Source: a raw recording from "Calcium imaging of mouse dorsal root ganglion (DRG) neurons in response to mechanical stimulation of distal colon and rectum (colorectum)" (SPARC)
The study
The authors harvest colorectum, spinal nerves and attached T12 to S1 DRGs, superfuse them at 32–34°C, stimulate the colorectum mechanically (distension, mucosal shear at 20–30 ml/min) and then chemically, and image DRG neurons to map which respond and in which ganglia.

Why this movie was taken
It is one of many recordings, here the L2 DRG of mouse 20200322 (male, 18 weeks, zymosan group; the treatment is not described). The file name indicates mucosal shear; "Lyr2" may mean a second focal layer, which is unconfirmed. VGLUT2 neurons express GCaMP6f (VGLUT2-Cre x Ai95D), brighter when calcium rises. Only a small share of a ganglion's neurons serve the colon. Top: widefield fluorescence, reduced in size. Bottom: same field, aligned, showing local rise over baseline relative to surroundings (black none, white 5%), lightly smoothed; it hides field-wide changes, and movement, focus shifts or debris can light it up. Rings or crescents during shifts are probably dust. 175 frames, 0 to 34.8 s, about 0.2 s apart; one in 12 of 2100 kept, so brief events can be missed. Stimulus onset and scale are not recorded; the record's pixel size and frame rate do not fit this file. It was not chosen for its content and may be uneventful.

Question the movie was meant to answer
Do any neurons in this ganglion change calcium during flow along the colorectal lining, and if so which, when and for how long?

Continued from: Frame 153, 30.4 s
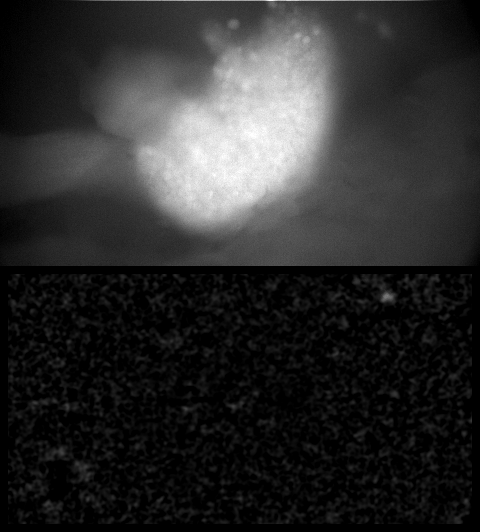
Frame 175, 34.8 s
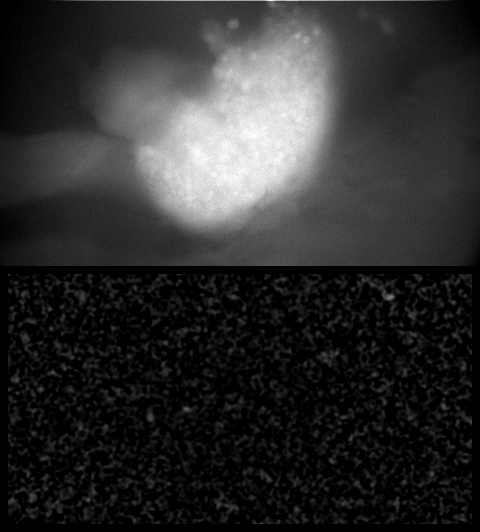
A second neuron fires near the end, at the ganglion margin beside the nerve-like strap. Its small, compact spot is absent through 33.0 s, appears at 33.2 s, holds in place at about 2% above baseline from 33.4 s, rises to about 3% at 34.6 s and is still raised in the last frame. A spike train that keeps calcium up for at least 1.6 s would fit. The loose bodies outside are strongly displaced at 32.6 s, but the ganglion itself moves by only a few hundredths of a soma width while the spot is up, so a residual shift is a poor explanation. The recording ends before its decay can be followed.

The lower-central neuron shows no further burst. The faint mid-ganglion marks stay in place without growing, and the gap below the strap comes and goes, as moving tissue would produce.

Overall, two neurons fired convincingly: the lower-central one at the start, near 8.0 to 9.4 s and near 17.6 to 20.2 s, and this one from 33.2 s. No group was recruited, and without an onset time none of these bursts can be attributed to mucosal flow.

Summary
VGLUT2 neurons of the L2 ganglion should receive colonic spikes along their axons. Calcium then enters the soma through voltage-gated channels and is cleared by pumps and exchangers, which GCaMP6f reports with a lag. Most imaged neurons stayed at baseline throughout. One lower-central neuron probably fired three times: it was already active at 0 s, with a second step at 1.4 to 1.6 s, and back at baseline by 2.4 s; it rose 2 to 3% from about 8.0 to 9.4 s; and it rose up to 4 to 5% from 17.6 to about 20.2 s. A second neuron, at the margin beside the nerve-like strap, rose 2 to 3% from 33.2 s to the end. Weaker candidates, in the upper-middle ganglion (about 14 to 16 s) and at the far margin (first 4 s), remain doubtful.

The main event was mechanical. From about 5 s the ganglion was tugged in growing pulses, with six large pulls between 7.0 and 11.6 s, about 0.9 to 1 s apart and up to roughly two soma widths. It moved almost rigidly, while weakly held tissue beside it swung farther, then crept back to rest by about 14 s. The mid-ganglion discs grew and thinned with displacement and are probably dust.

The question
The movie answers this partly. Two neurons changed calcium convincingly: the lower-central one for up to about 2 s, 1.5 s and 2.5 s, and the one beside the strap for at least 1.6 s. No group of neurons gave a detectable sustained response. The middle burst came during the tugging, yet it cannot be movement alone, because the soma was silent at the same tissue positions before and after.

Stimulus onset is not recorded. In a distension recording of this ganglion, the ganglion was displaced in four steps of about 5 s, resembling the published distension protocol (PMC6513768), so the colon can probably pull on it. The pulses from about 5 to 12 s may therefore mark flow. Even so, only one burst falls in that window and the others fall outside it, so flow is not shown to cause any of them. Brief or deeper responses, and field-wide changes, could have been missed.

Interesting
1. The same two somata also brightened in another shear recording and in a distension recording of this ganglion, at times with no common relation to tissue movement. Slow spontaneous bursting, perhaps from sensitization, fits at least as well as colonic input. I have good confidence that each is one recurring cell and low confidence in the cause. Full-rate traces, timed flow on and off, a nerve block and retrograde labelling from the colon would test it.

2. Repeated pulls about 1 s apart recruited no group of neurons, so somata and nearby axons may tolerate being carried along when internal strain is small, here probably about 1% or less. Confidence is moderate for the lack of a large response and low for the tolerance, since motion can hide small signals. Graded nerve tugs with a calcium-insensitive reference label would test it.

3. The pulses could be a pump pushing fluid through the colon, transmitted along the nerve. The other shear recording of this ganglion also shows a bout of movement that begins and ends within the film, but a T13 ganglion from another mouse barely moved during shear. Confidence is low to moderate. Logging pump state and colonic pressure, and repeating with flow off or the nerve cut, would separate perfusion, gut movement and chance.

